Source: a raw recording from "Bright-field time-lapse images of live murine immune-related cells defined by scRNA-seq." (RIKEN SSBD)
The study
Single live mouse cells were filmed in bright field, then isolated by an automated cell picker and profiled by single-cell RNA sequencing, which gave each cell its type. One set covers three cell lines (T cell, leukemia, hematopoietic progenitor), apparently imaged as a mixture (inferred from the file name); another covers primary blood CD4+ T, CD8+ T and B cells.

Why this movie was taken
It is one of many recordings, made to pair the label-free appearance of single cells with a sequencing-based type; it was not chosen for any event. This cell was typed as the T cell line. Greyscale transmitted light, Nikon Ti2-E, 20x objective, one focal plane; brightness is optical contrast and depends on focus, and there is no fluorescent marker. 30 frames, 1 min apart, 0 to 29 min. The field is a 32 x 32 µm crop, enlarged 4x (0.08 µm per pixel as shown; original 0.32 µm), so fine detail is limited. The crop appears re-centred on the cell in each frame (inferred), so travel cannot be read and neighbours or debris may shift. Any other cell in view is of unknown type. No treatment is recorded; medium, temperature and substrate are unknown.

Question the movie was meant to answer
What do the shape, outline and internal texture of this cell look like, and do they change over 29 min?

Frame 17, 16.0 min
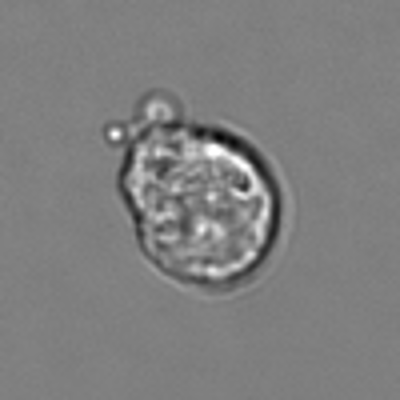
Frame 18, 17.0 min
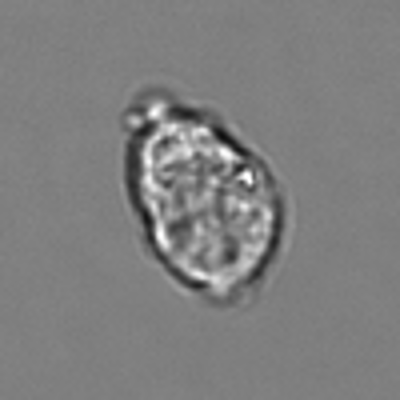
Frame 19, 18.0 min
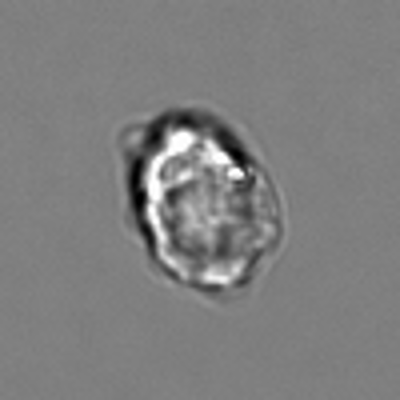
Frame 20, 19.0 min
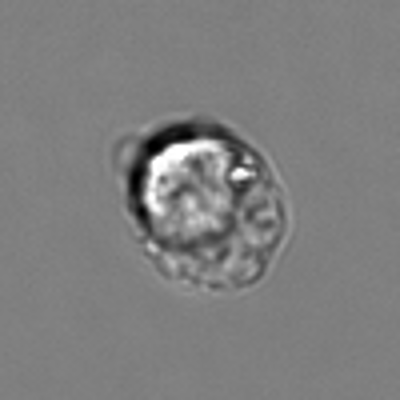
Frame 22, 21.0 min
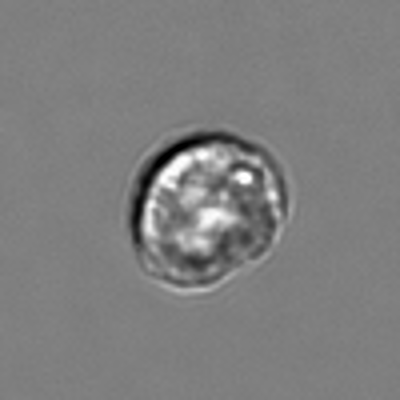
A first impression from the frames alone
The landmarks reappear in mirror order, as if the tail pole passed through the optical axis. Frames: up to 16 min, going counterclockwise around the outline, the inclusion comes first, then the sphere, then the knob. At 28 to 29 min the order is reversed: knob, sphere, inclusion. In-plane turning cannot mirror such an order, but carrying the pole above or below the body can. The notes rested the roll on area and rim thickness; this is a separate line of evidence. Inference: the pole crossed the line of sight between about 18 and 25 min. Caveats: the stalk is flexible and could have swung past the sphere, and the mirror order alone does not separate a whole-cell roll from the pole sliding over the surface.

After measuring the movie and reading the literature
A T cell's tail reappears in mirror image
In one filmed T cell, a small ball and a knobbed stalk on its rear disappear from one side for about five minutes and return on the other in mirror-image order, as if the tail had passed over or under the cell, but depth was not recorded and a swinging stalk or a new tail is not excluded.

The deciding test, depth imaging, cannot be run on this file. What follows is one event in one cell.

This T-line cell carries a pale sphere about 3 µm wide and a short stalk with a dark knob at one end, and a dense inclusion in its body. The first reader saw that the three return in mirror order after the tail is lost from view.

Seen: the order does reverse. The inclusion-sphere-knob triangle has one handedness in 17 of 17 frames from 1 to 17 min and the opposite in 3 of 3 at 27-29 min. An automatic template confirms the knob in 9 of the early and 2 of the late frames. A reflection relates the two arrangements far better than an in-plane turn. Cropping, enlargement and contrast setting cannot mirror an image, and nothing was averaged.

The order proves less than claimed. The stalk is loose: at 5-6 min the landmarks were almost in line without any inversion, so a small swing could have flipped the sign. The inclusion lay within 1.7 µm of the cell centre from 1 to 7 min, so it is not a fixed tail marker. The rigid 3D fit the reader proposed cannot decide, because mirrored and shuffled data fit nearly as well. The knob looks alike early and late, but an object this small gives only weak proof of identity.

The path is better evidence. The sphere leaves at upper left (145°) at 19 min, is not seen outside the outline by eye for about five minutes, and is back at right (4°) by 25 min. My outline detectors cannot confirm the absence, since they miss the sphere in some frames where it is visible. Body area dips at 22 min and recovers, by 20-24% depending on threshold, more than in four other movies. An inclusion that turns with the sphere fits better than a stationary one, 13.6 against 20.5 µm², though the sphere itself then fits slightly worse and the turn angle is poorly fixed.

Inferred: the tail passed over or under the cell (about 70%). Untested: whether the whole cell turned or the tail slid over its surface, what drove it, and whether it recurs. The five other movies show no pair of external landmarks.

The record reports nothing of this kind and no paper was found. The nearest paper opened reads 3D rolling of sperm from handedness and defocus in one plane (PMC9790903); cell rotation has been tracked from internal spots in HL-60 cells (PMC5349612). Only the application to one T-cell tail is left as new. Its use is mainly a caution that single-plane outlines of such cells may change because the cell turns.

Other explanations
1. Pole slides over the surface, body keeps its orientation (about 22%, inside the 70%). For: the inclusion stays in the upper right; the cell is remodelling, with a thin margin at 19 min. Against: the area dip, and a stationary inclusion fits worse. Not excluded, since the inclusion could also move on its own.
2. New tail: the old sphere and knob retract and a similar pair forms (about 15%). For: 5 min gap; cone or disc at 26-27 min before the pair is clear; sphere contrast differs late. Against: similar knob profile and S-K spacing, but a blob this small, near the optical limit, gives a similar profile whatever it is, so identity is supported only weakly.
3. Stalk swings past the sphere (about 10% as the whole explanation, more as a contributor). For: near-collinear at 5-6 min; stalk direction varies by about 100° without inversion. Against: sign never reversed in 17 early frames, and it does not explain the pole changing sides out of sight.
4. Marking, crop or processing artefact (about 5%). Re-centring, 4x enlargement and fixed contrast cannot mirror an image; no averaging was applied and no duplicate frames were flagged in the main movie. Enlargement limits size and position accuracy, and single-plane projection is what leaves rivals 1-3 open.

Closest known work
Nearest opened: PMC9790903 (passages). Human sperm in an optical trap; defocus pattern of micron-size structures plus projected turning direction gives rolling handedness. Same: handedness and off-focus contrast in one plane used to infer 3D rolling. Differs: sperm, calibrated focus. Left as new: only the application to one T-line cell's tail landmarks.
- PMC5349612 (passages): rotation tracking of rolling HL-60 cells from intracellular spots. Same: landmarks report whole-cell rotation. Differs: rolling on P-selectin, 30 frames per second, no tail.
- PMC9090490 (passages): lattice light-sheet 3D shape of migrating T cells with the uropod as landmark. Differs: in matrix, true 3D.
- PMC2808253 (passages): nocodazole-treated T cells form transient uropod-like protrusions and turn often. Relevant to the new-tail rival.
- PMC3212573 (passages): swimming amoeboid cells carry side-bumps rearward. Relevant to the sliding rival.
- PMC3540069 (not opened, listing): self-rotation of cells including lymphocytes in an AC field.

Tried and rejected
- Rigid three-point fit, 0.30 µm rms. Few spare degrees of freedom; not used as evidence.
- Rigid four-point fit. Mirrored and shuffled data fit nearly as well; fitted orientations jump by 95-145° between some adjacent frames.
- Bright spots inside the body. Common in many frames, so the 22-23 min spot is only suggestive.
- Outline detectors. Threshold regions miss the sphere at 0 min; the ellipse test finds nothing at 18-25 min but also nothing at 1, 2 and 27 min, when parts are visible, and gives false hits elsewhere (for example 13 and 26 min).
- Knob template. Fails in 8 of 17 early and 1 of 3 late frames.
- Area drop of 24%. About 20% from 17 to 22 min with a lower threshold.
- Above or below. Not assigned: focus calibration unknown, and knob contrast flips several times.

